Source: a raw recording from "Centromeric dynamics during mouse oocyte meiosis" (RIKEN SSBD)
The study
Confocal time-lapses of mouse oocytes in meiosis, on SUMO, PIAS ligases, Sgo2 and PP2A at centromeres, and on centromeric cohesion.

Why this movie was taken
It is one of several recordings of oocytes expressing mNeonGreen-PIAS(dn)-Rec8f-CENP-C, dominant-negative PIAS tethered to kinetochores through what is, by its name, a cleavable Rec8 fragment. A companion set uses a fragment named non-cleavable (nc). Left panel: fluorescence, a maximum projection of 10 planes 2.6 µm apart; green is mNeonGreen on the fusion, magenta is H2B-mCherry (chromosomes). Right panel: transmitted light, middle plane only, so the panels do not show the same depth. 0.119 µm per pixel, 30 µm field. 147 frames about 6.02 min apart, 0 to 879 min; 15 are missing and black. The stage at the first frame is not recorded, and no treatment time is given. Whole-field jumps are probably the microscope re-centring on the chromosomes. Images are smoothed, gamma 0.8, with one fixed contrast per channel, so a weak channel can show mostly background; bleaching is uncorrected. Depth is lost in the projection.

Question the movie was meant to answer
Not stated; presumably, where is the tethered fusion over time, and how do the chromosomes behave in its presence?

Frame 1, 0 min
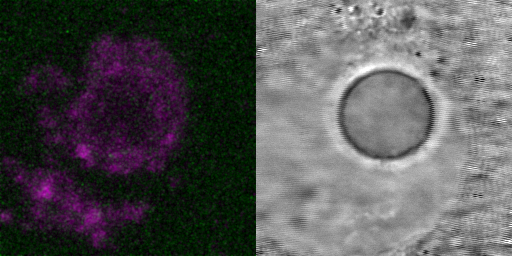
The oocyte is still in prophase I arrest, with its germinal vesicle intact. Smooth nucleoplasm meets granular cytoplasm along a curved border, and a round nucleolus about 11 µm wide sits inside. H2B-mCherry marks decondensed chromatin that rims the nucleolus and trails off as strands to one side. The rim resembles the "surrounded nucleolus" state of fully grown, usually meiotically competent oocytes; the brighter clumps are probably heterochromatin. No individual bivalents are resolved.

On resumption, mouse oocytes normally break down the nuclear envelope, condense 20 bivalents and build a spindle. Crossovers and Rec8 cohesin on the arms hold homologues together until separase cleaves that Rec8 at anaphase I. Sgo2 recruits PP2A to protect centromeric Rec8, so sister chromatids stay paired until meiosis II.

PIAS proteins are SUMO ligases, and the fusion should hold a dominant-negative version at kinetochores through CENP-C. If separase cuts the Rec8 linker, mNeonGreen-PIAS(dn) should leave kinetochores around anaphase I, making the tag a possible readout of cleavage as well as location. The movie can test whether chromosomes still align and separate with it present.

No centromeric mNeonGreen foci stand out from background yet, so the fusion may be scarce, dispersed or too dim at this contrast.

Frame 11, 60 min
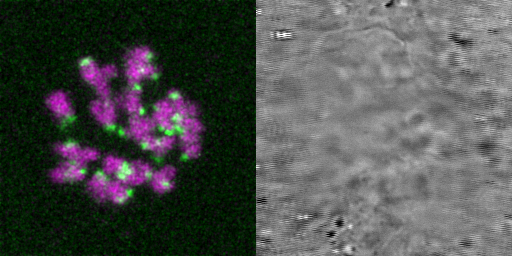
The oocyte has resumed meiosis: it broke down its germinal vesicle between 18 and 30 min and is now in early prometaphase I. The nucleolus and nuclear border are still clear at 18 min. By 24 min the nucleolus has shrunk to a remnant about 2 to 3 µm wide within a fading nuclear outline, and by 30 min neither can be traced. CDK1 activation normally drives this switch. H2B-mCherry chromatin, which brightened only gradually until 18 min, then brightens and compacts within 12 min. By 60 min it has resolved into thick, partly separate bodies, probably bivalents, in a cluster about 18 µm across, with no metaphase plate. A thin, wavy line beside the cluster at 54 to 60 min is probably a remnant of the ruptured envelope.

The fusion appears as faint foci at 30 min, then as bright spots, many at chromosome ends, as expected for kinetochores on telocentric mouse chromosomes. Cytoplasmic fusion may gain access once the envelope opens, though kinetochore maturation, continuing translation or centromere compaction could also contribute. Tethered PIAS(dn) has therefore not prevented condensation. Several foci border a chromosome-free cleft, perhaps where microtubules are gathering, but no spindle is labelled.

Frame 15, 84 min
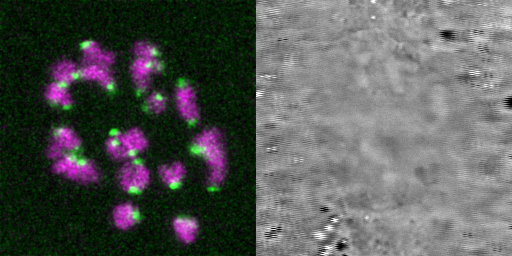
The bivalents are individualising and moving outward, as prometaphase I chromosomes typically do when the microtubule mass among them grows. The crowded cluster loosens by 72 min, and by 84 min H2B-mCherry marks well-separated bodies spread over about 21 by 24 µm, up from roughly 18 µm, many of them around open, chromosome-free space. In other mouse oocytes, bivalents are carried to the surface of a microtubule ball before congressing. The same is probably happening here, although no microtubules are labelled and the projection could place chromosomes above or below the ball in its apparent interior.

The fusion stays concentrated in discrete centromeric foci. A few elongated bivalents now carry foci at opposite ends, as expected if homologous kinetochores are being drawn apart while the arms stay linked, but this does not establish stable bipolar attachment. Others show foci on only one visible side, and no metaphase plate has formed. With PIAS(dn) tethered, early chromosome spreading still proceeds. The retained foci give no sign of linker cleavage.

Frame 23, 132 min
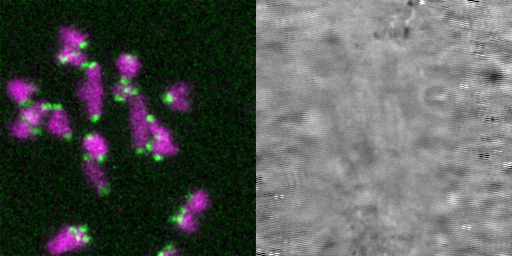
The oocyte is still in prometaphase I, about 1.8 h after envelope breakdown, and more of its bivalents are now under pulling forces. One inner bivalent stays stretched from about 102 min onward. By 132 min it and a neighbour are each about 6 to 7 µm long, with thin, dim arms and fusion foci at opposite ends. Their long axes run roughly parallel, suggesting that microtubule forces are acquiring a common axis. Other inner bivalents change length or orientation between frames, so these attachments are probably still being remodelled.

Outer bivalents have drifted farther away, some partly leaving the field. Several keep their centromeric foci facing inward and their arms outward, as in the prometaphase belt of other mouse oocytes, where kinetochores face the spindle while arms are pushed out. Spindle shape cannot be confirmed here.

The stretched bivalents have not come apart, so arm cohesion is holding. The fusion remains at centromeres, giving no sign of linker cleavage, and no plate has formed, which is unremarkable this early.

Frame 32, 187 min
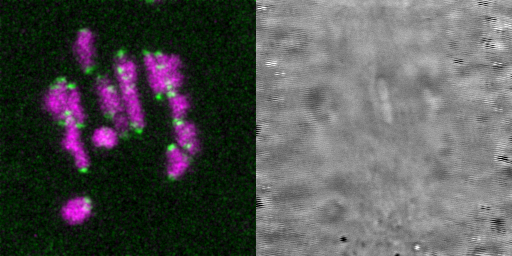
The oocyte is turning scattered bivalents into a bipolar array, in mid to late prometaphase I. At 144 min stretched, parallel bivalents form only a central group. By 157 min more have foci at opposite ends, and by 187 min most visible bivalents share one axis and have gathered into a group roughly 17 to 18 µm across. This is what homologous kinetochores pulled toward opposite poles should look like, so the unlabelled spindle is probably bipolar by now.

Bivalents are still staggered along this axis, so orientation is running ahead of congression and there is no tight plate. One lies well outside the group with its foci on the group-facing side, and another sits at the opposite field edge, so both probably still need to congress or correct their attachments.

Arm cohesion is resisting the tension: stretched bivalents remain joined, although overlap probably exaggerates the longest. The fusion stays at centromeres, so tethered PIAS(dn) has not blocked apparent biorientation or visibly lost its linker.

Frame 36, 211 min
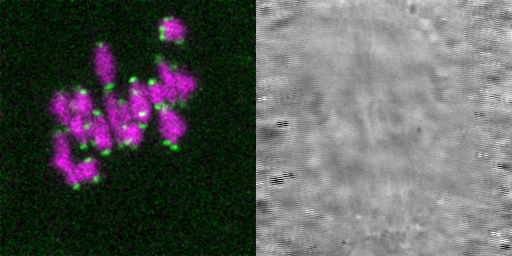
The oocyte is now congressing its bivalents, moving from late prometaphase I toward a plate. At 187 min the bivalents were staggered along the shared axis. By 211 min most lie side by side in a tilted, irregular band, many with fusion foci facing opposite ways. The change is clearest after 199 min, as expected if opposing pulls and pushes on the arms are balancing near the equator of the unlabelled spindle.

The two outliers are being drawn in. The one with group-facing foci reaches the edge of the group by about 199 min and now shows foci on opposite sides, suggesting it is reorienting. The other approaches by 205 min, then lies slightly apart again, so its attachment is probably unsettled. Another bivalent remains poleward of the band despite foci at both ends: apparent biorientation does not guarantee alignment.

Bivalents look shorter, partly because overlaps have resolved, and show no sign of separating. Tethered PIAS(dn) still permits congression, and its retention at centromeres gives no sign of linker cleavage.

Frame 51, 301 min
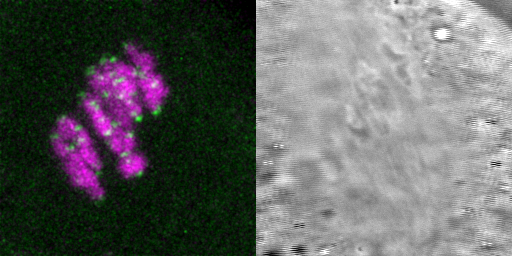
The oocyte has gathered its bivalents into a denser but uneven equatorial array, still before anaphase I. The outer bivalent nearest the group at 211 min has joined by 229 min. Thereafter bivalents shift back and forth along the spindle axis: some protrude poleward at 241 and 253 min, the array is more compact by 289 min, and one bivalent sits poleward again at 301 min. Centromeric foci do not form two clean rows, so attachments are probably still adjusting, although overlap may hide some order.

The bivalents' shared axis has also turned, mostly by 241 min, suggesting spindle rotation or rotation of the whole oocyte. The cell edge then enters view by 289 min, beside one end of the plate. The spindle is perhaps nearing the cortex, as in other mouse oocytes where actin moves it, but oocyte shift or rotation is possible.

About 4.5 h after envelope breakdown, no homologues have separated and the fusion remains at centromeres. Some foci look dimmer, but bleaching or overlap could explain that.

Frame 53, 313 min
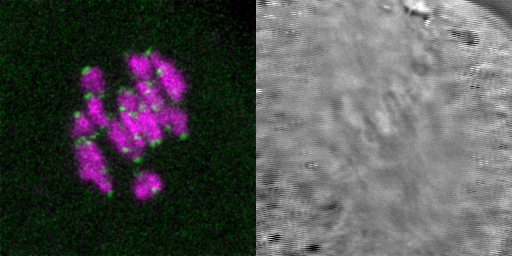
The oocyte's equatorial array has loosened, so bivalent alignment is still unstable or anaphase I is just beginning. The bivalent that sat poleward at 301 min, touching the group, is now clear of it. Its fusion foci lie on roughly opposite sides, so it looks like an intact, misaligned bivalent. At the other side of the array, the overlapping long bodies have given way to smaller, staggered ones, at least two of them with a focus on the outward, poleward end.

Separating homologues would look like this, but so would small bivalents sliding past one another. I favour continuing misalignment: several bodies still carry foci at both ends, including a long one, and chromosomes have not parted into two sets. At about 4.7 h after envelope breakdown, anaphase I would also be rather early for a mouse oocyte.

The fusion remains clearly at centromeres, giving no sign of linker cleavage. Sustained movement toward both poles would support anaphase; regathering would support unstable alignment.

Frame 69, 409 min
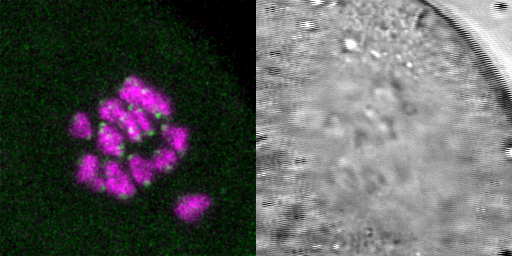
The oocyte tightened its plate and then lost that order, so alignment remains unstable and anaphase I has not begun. By 361 min the bivalents had regathered near the equator, long axes roughly parallel and many with fusion foci at opposite ends. The gap then dividing them ran along that axis, so it split the plate sideways rather than parting homologues toward the poles. This argues against anaphase at 313 min.

By 379 min bivalents again sit poleward, and by 409 min many surround a chromosome-free space, several with foci facing inward. One lies about 6 µm from its nearest neighbour, probably the earlier outlier escaping poleward again. The bivalents are probably losing balanced bipolar tension, although a tilted spindle seen partly end-on could also produce a ring and shorter bodies.

About 6.4 h after envelope breakdown, most centromeres retain the fusion. The distant bivalent lacks an obvious focus, but depth or bleaching could explain that. PIAS(dn) might impair attachment correction; without a control, this remains a guess.

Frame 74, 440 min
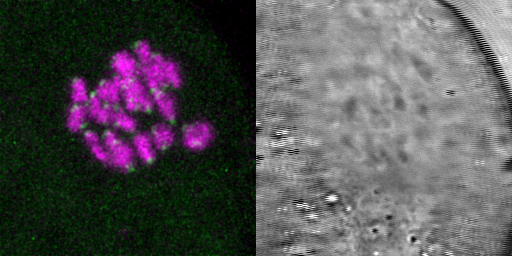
The oocyte is still adjusting its bivalents before anaphase I, about 6.9 h after envelope breakdown. The ring-like opening of 409 min closes by 421 min as bivalents gather into a compact, tilted band. That order loosens again, and by 440 min they lie staggered along their shared axis, with a chromosome-free cleft across the group. Homologue separation could open such a cleft, but several bivalents beside it still carry fusion foci at opposite ends, so whole bivalents have shifted apart and arm cohesion is holding. This repeated tightening and loosening favours unstable alignment, although a tilting spindle could contribute.

The outlier has moved closer, from about 6 to 4 µm between centres, with a retreat at 433 min. It changes between oval and round, so it is probably turning. At 433 and 440 min it shows a faint focus on its group-facing side, making its missing focus at 409 min more likely a visibility problem than loss of the fusion. Both homologous kinetochores may face the same pole. Other centromeres also retain the fusion, with no sign of linker cleavage.

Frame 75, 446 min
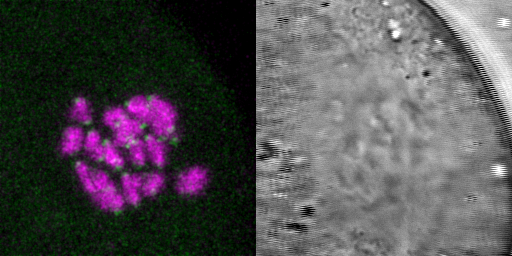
The oocyte is still shuffling whole bivalents along the spindle axis rather than separating homologues. The bivalents on one poleward side have closed in on the rest, shortening the group from about 15 to 14 µm, and slender bivalents now fill part of the open space at the centre of the array. A narrower cleft remains beside the row on the other side. Several bivalents next to it keep fusion foci at or near both ends, so arm cohesion still joins the homologues. A partly refilled cleft fits unstable alignment better than anaphase, in which the gap should widen steadily.

The outlier has not joined. It has turned from round to oval and lies about 4.5 µm from its neighbour, a difference within its usual wandering. No clear focus is visible on it now, which probably reflects orientation or dimness, because other centromeres retain the fusion. The cell edge moved with the group, so most of the overall displacement is not spindle migration.

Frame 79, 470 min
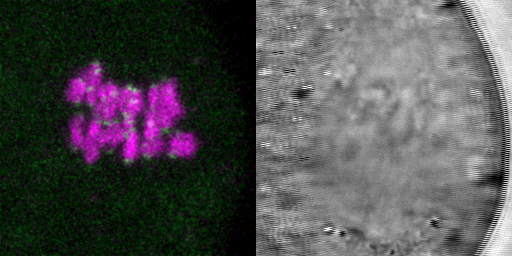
The oocyte is drawing its bivalents back into a compact plate, still in metaphase I at most, about 7.4 h after envelope breakdown. The cleft of 446 min fills by 452 to 458 min, and most bivalents now lie close together with nearly parallel long axes, in an array about 9 µm deep along that axis, apart from one pair or group that protrudes poleward.

The outlier has approached too: it reaches its neighbour's edge by 458 min and stays beside it, about 3.5 to 4 µm between centres. A faint focus sits on its lower, poleward side, and one on the opposite side at 464 min, so it may be gaining bipolar attachment.

The array looks two-tiered, as separating homologues might. However, centromeric foci lie between the tiers as well as at the outer ends, which fits staggered whole bivalents better than centromere-led separation. Arm cohesion therefore probably still holds, and retained fusion gives no sign of linker cleavage. Earlier plates loosened, so this one may not last.

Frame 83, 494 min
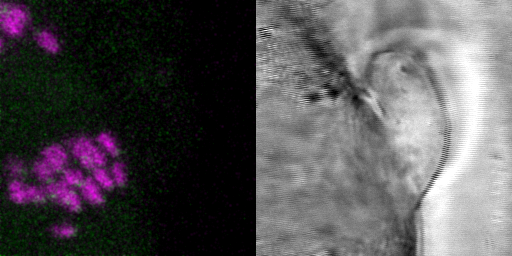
The oocyte has probably entered anaphase I, about 7.8 h after envelope breakdown, though the start falls in an unseen interval. Through 476 and 482 min the bivalents only loosen again, to about 11 µm deep along the spindle axis, with the fusion still in about 30 discrete foci, though at roughly half their early prometaphase contrast. By 494 min at least two or three chromosome bodies lie about 15 µm from the main group, partly outside the field, in roughly the direction its chromosomes' long axes point. That far exceeds earlier wandering.

The cortex has also changed from a smooth arc to a bulge roughly 18 µm long, creased at its base, possibly a forming polar body. It contains no clear chromosomes, and the whole field has shifted, so oocyte movement or cortical deformation remains possible.

Segregation looks uneven: one body sits alone beyond the main group, which may still include bivalents. Centromeric foci are fainter and fewer, but still discrete in both groups. Separase cleavage of the linker would dim them, yet companion oocytes with the non-cleavable linker also lose about a third to nearly half of their focus contrast across anaphase, so this drop does not by itself report cleavage. If this is anaphase, tethered PIAS(dn) did not prevent it.

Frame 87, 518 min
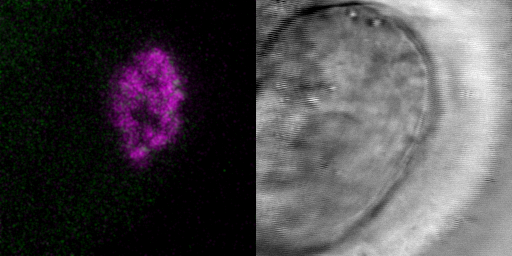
The oocyte is completing anaphase I and dividing its cytoplasm, so this interval supports the tentative call at 494 min. By 500 min the gap between the two chromosome sets has widened from roughly 11 to 18 µm, and a creased furrow lies between them. The bulge has become a lobe holding one set, with the other on the far side of the furrow, as expected when spindle midzone signals position the cleavage ring.

After 500 min only the lobe's set remains in view. Its chromosomes merge into a mass about 9 by 15 µm, with a chromosome-free centre by 512 to 518 min. The earlier lone body probably joined it.

The lobe spans nearly 30 µm. That is within the usual range for a first polar body, whose width in control mouse oocytes averages about 41 to 43% of oocyte diameter (PMC7341875), or over 30 µm for an oocyte of about 75 to 80 µm. Neither abscission nor chromosome numbers can be judged. The fusion persists as roughly 15 weak foci, several facing the cortex, where centromeres leading anaphase would lie. Their weakness could reflect partial linker cleavage, bleaching or both. Tethered PIAS(dn) evidently did not block homologue separation altogether.

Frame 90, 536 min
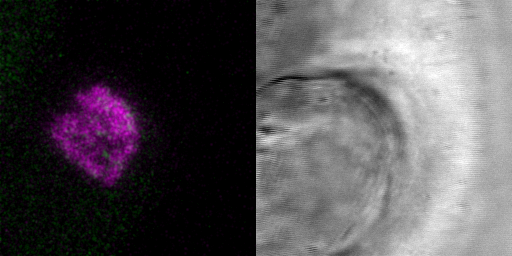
The oocyte is in late anaphase or telophase I, and its lobe is probably rounding up as cytokinesis proceeds. The lobe's middle-plane outline has narrowed from nearly 30 to about 20 µm, its border still creased away from granular cytoplasm, likely the rest of the oocyte. Rounding would do this, but lobe tilt or drift would also shrink a single optical slice, and abscission cannot be judged.

The H2B-mCherry mass shifts together with the cortex and stays against it, so its apparent travel is mostly lobe or whole-oocyte movement. It becomes shorter and broader, from about 9 by 15 to 10.5 by 12 µm, and its chromosome-free centre partly fills by 530 to 536 min. Chromosomes are probably clustering as the anaphase spindle is remodelled, though a turning ring would look similar.

The fusion persists as about a dozen weak foci that exceed the cytoplasmic background, several facing the cortex and one or two near the mass's centre. Some fusion is therefore still at centromeres, so any linker cleavage is incomplete.

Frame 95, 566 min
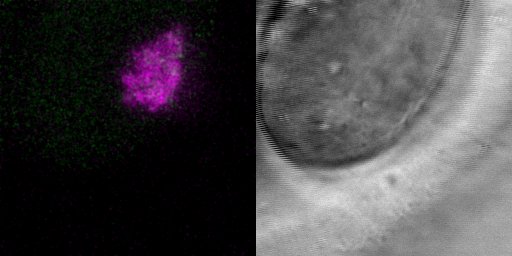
The oocyte's lobe now looks much more like a first polar body, about 9 h after envelope breakdown. By 566 min it has a smooth, rounded border on three sides, about 25 µm across and far smaller than a whole oocyte. Its far end is out of view, so abscission is unresolved.

The lobe's chromosomes are still clustered, with no sign of decondensing into a nucleus. H2B-mCherry opens into a clear ring about 11 by 12 µm by 554 min, then becomes an irregular mass and, by 566 min, a denser one about 7.5 by 10 µm. A ring or cup turning edge-on would look this way; real compaction may contribute. The reopening weakens the earlier idea that the filling centre at 536 min reflected clustering. The mass also changes position relative to the visible border, so the lobe or its spindle remnant has probably rotated.

Fusion patches remain weak, mostly near the rim, with a few distinct foci still present at 566 min. A faint haze fills the lobe's cytoplasm. Released PIAS(dn) could contribute, but so could untethered fusion or autofluorescence.

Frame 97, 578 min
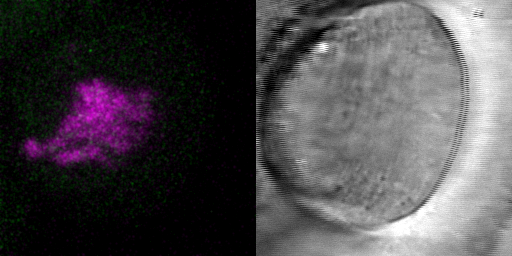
The oocyte's lobe now looks like a nearly closed first polar body of ordinary size, and the chromosomes inside it are spreading rather than forming a nucleus. Its middle-plane outline, about 24 by 27 µm by 578 min, is almost wholly in view and meets a dark, creased border on the side where the oocyte probably lies. That suggests advanced cytokinesis, though a narrow bridge outside this plane could remain.

The H2B-mCherry mass opens to about 11 by 11 µm at 572 min, then stretches to about 15 µm, with a tapering arm ending in a small, separate-looking body. The quick reopening shows that the compactness at 566 min was mostly orientation, not compaction. The spindle remnant is probably loosening its hold on the chromosomes, but rotation could expose the arm too. A chromatin bridge is possible, but the arm does not clearly cross the lobe's border.

The fusion is reduced to a few spots barely above background. Linker cleavage, bleaching or blurring could each explain that.

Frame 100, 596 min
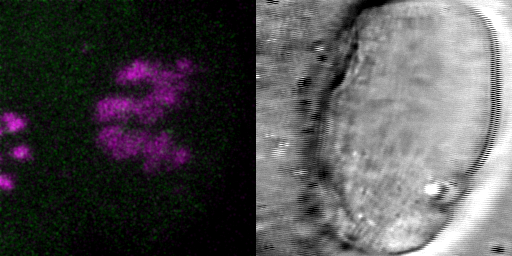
The oocyte has completed chromosome segregation to both sides of the division, and its own set is back in view for the first time since about 500 min. From 584 min, and clearly by 590 to 596 min, small, compact H2B-mCherry bodies lie in the granular cytoplasm beyond the creased border, with 8 µm separating them from the lobe's mass. They stay condensed and separate, so the oocyte is probably moving into meiosis II without rebuilding a nucleus. The detached body seen at 578 min may have belonged to this set rather than to the lobe's arm.

Two or three weak fusion spots sit on these chromosomes at 590 to 596 min. Having left the field since anaphase, this set was probably spared some bleaching, so its faint spots suggest that much of the fusion has gone from the centromeres but some is still tethered. Only part of the set is in view.

The polar body's chromosomes break into clusters, then by 596 min three rough rows, consistent with spindle-remnant disorganisation or rotation. Its outline lengthens to about 21 by 30 µm, and a sharp fold at 590 min gives way to a shallow notch beside a vesicle-like body: its cortex is still deforming, and abscission remains unproven.

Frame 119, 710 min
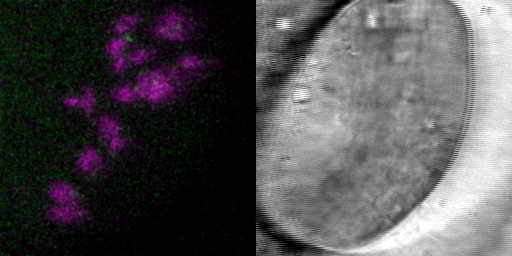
The polar body's chromosomes are now scattering through its cytoplasm, probably because the spindle remnant no longer holds them together. At 596 min H2B-mCherry marked three rows within about 12 by 13 µm. These break into separate bodies by 614 min, and by 674 min the bodies spread over nearly 30 µm, along much of the lobe's length. Rotation alone would hardly explain a spread roughly twice that of any earlier view. The bodies keep rearranging but stay condensed, with no nucleus forming. Residual microtubules or cytoplasmic flow could be moving them.

The border with the oocyte loses its notch and becomes a smooth, continuous line by 674 min. The rounded-off lobe, which stays within its outline without lysing, is therefore probably a separate cell, though a bridge outside this plane is still possible. The oocyte's own chromosomes still carry several weak fusion spots at 602 to 608 min, before they fade at the field edge by 614 min and are gone by 620 min, so its meiosis II cannot be followed.

The fusion does not regain its earlier strength on the polar body's chromosomes, but weak spots still stand out on a few of them, most clearly at 644 and 710 min. Some tethered fusion may therefore remain.

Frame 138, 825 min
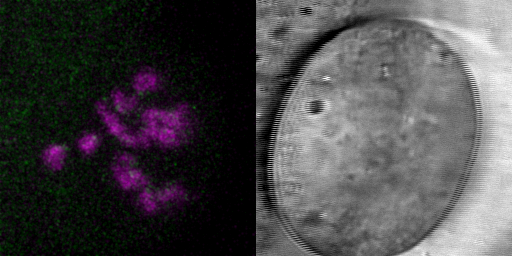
The polar body is still rearranging its chromosomes without gathering them onto a plate or forming a nucleus. Its H2B-mCherry bodies spread over about 26 µm at 728 min, form an open arc by 771 min, stretch across the cell at 789 min and occupy about 17 by 17 µm by 825 min. Because the spread has repeatedly widened and narrowed, this last view does not establish regathering. The cell's middle-plane outline also becomes nearly round, about 25 µm across, at 771 to 789 min and then oval again, so tumbling probably explains part of the movement. The changing spacing suggests residual microtubules or cytoplasmic flow also contribute.

The chromatin stays condensed, perhaps because CDK1 activity persists. Overlapping bodies prevent counting, so sister-chromatid cohesion cannot be judged. The polar body remains intact, with a few vacuole-like bodies but no fragmentation.

The fusion stays far below its level before anaphase. Weak spots still show on some chromosomes, including at 825 min, but they are too faint and changeable to follow from frame to frame.

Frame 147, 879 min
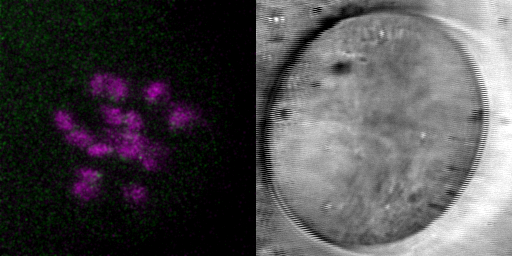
The polar body ends the movie alive-looking but still without an organised division or a nucleus, more than six hours after anaphase I. Its H2B-mCherry bodies, about 17 by 17 µm across at 825 min, form two loose groups spread over about 23 µm by 855 to 867 min. By 879 min they are back within about 18 by 15 µm. That brief split is not a sustained segregation. It fits chromosomes drifting without a stable spindle, probably moved by residual microtubules, cytoplasmic flow and tumbling of the cell, whose outline is again nearly round. Chromatin remains condensed, and the intact border shows no lysis or fragmentation.

Centromeric fusion does not recover, though a few weak spots still exceed the background at 879 min. Its slow dimming through meiosis I and drop at anaphase would fit separase cutting the Rec8 linker, but companion oocytes with cleavable and non-cleavable linkers lose overlapping shares of focus contrast at anaphase, and both keep foci on the chromosomes that stay in the oocyte. The drop here is therefore not evidence of cleavage on its own. With PIAS(dn) tethered, homologues aligned unstably yet still segregated. Without an oocyte lacking PIAS(dn), that instability cannot be attributed to it.

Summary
This oocyte resumed meiosis, segregated homologues and formed a polar body of ordinary size. It began in prophase I with chromatin around the nucleolus (0 min), then broke down its nuclear envelope between 18 and 30 min. Chromatin condensed into bivalents as the fusion appeared at centromeres.

The bivalents spread by 84 min, and most shared one axis by 187 min, as expected when kinetochores pull homologues oppositely against arm cohesion. Congression (211 min) gave only temporary plates: alignment tightened and loosened repeatedly until 482 min, with an outlier wandering from about 379 min.

Anaphase I probably began between 482 and 494 min, when separase normally cleaves arm Rec8. Two chromosome sets and a furrow were visible by 500 min, and condensed chromosomes lay on both sides of the border by 590 to 596 min. The polar body's set then scattered without forming a nucleus, through 879 min. The oocyte's set left view, so its meiosis II was not seen.

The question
The movie answers partly. The fusion is undetectable at 0 min and sits in discrete centromeric foci from 30 min. These lose about half their contrast between 84 and 482 min, then drop further by 494 min. Weak foci remain on the polar body's chromosomes to about 566 min, with faint spots afterwards, and on the oocyte's chromosomes at 590 to 608 min. Separase cutting the linker could contribute, but the drop does not prove it. Across anaphase, two companion oocytes with the cleavable linker lost about 38 and 53% of focus contrast, and two with the non-cleavable linker about 36 and 45%. Both kinds kept foci in the oocyte's set, so bleaching alone need not erase them. This movie mostly follows the polar body's set, which makes its deeper loss hard to compare.

With PIAS(dn) tethered, bivalents condensed, apparently bioriented, aligned unstably and segregated (494 to 500, 590 to 596 min). Segregation accuracy, sister cohesion and any PIAS(dn) effect remain unresolved without chromosome counts and an oocyte lacking PIAS(dn).

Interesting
1. The bivalents repeatedly lost alignment from 211 to 482 min, and anaphase came about 7.8 h after envelope breakdown. Four companion oocytes entered it after roughly 6 to 7 h, and a fifth had not by 803 min. Attachment correction may be impaired, or a tilting spindle may exaggerate the disorder. I am fairly sure of the instability, unsure of its cause. Image labelled microtubules in 3D, with catalytically active PIAS and CENP-C-only controls, and test cold-stable attachments.

2. The fusion dropped at anaphase with either linker. Dimming may mix partial cleavage, bleaching and changing chromosome geometry; protection of the Rec8 fragment at centromeres is a guess. The overlap is measured, but in few oocytes. Follow the oocyte's set at matched exposure with both linkers, with and without separase activity.

3. The polar body's chromosomes dispersed from about 614 min yet stayed condensed to 879 min. The spindle remnant may have failed while CDK1 stayed active. Dispersal is fairly certain, despite tumbling; the mechanism is not. Image tubulin and a CDK1 sensor, and inhibit CDK1 after anaphase.

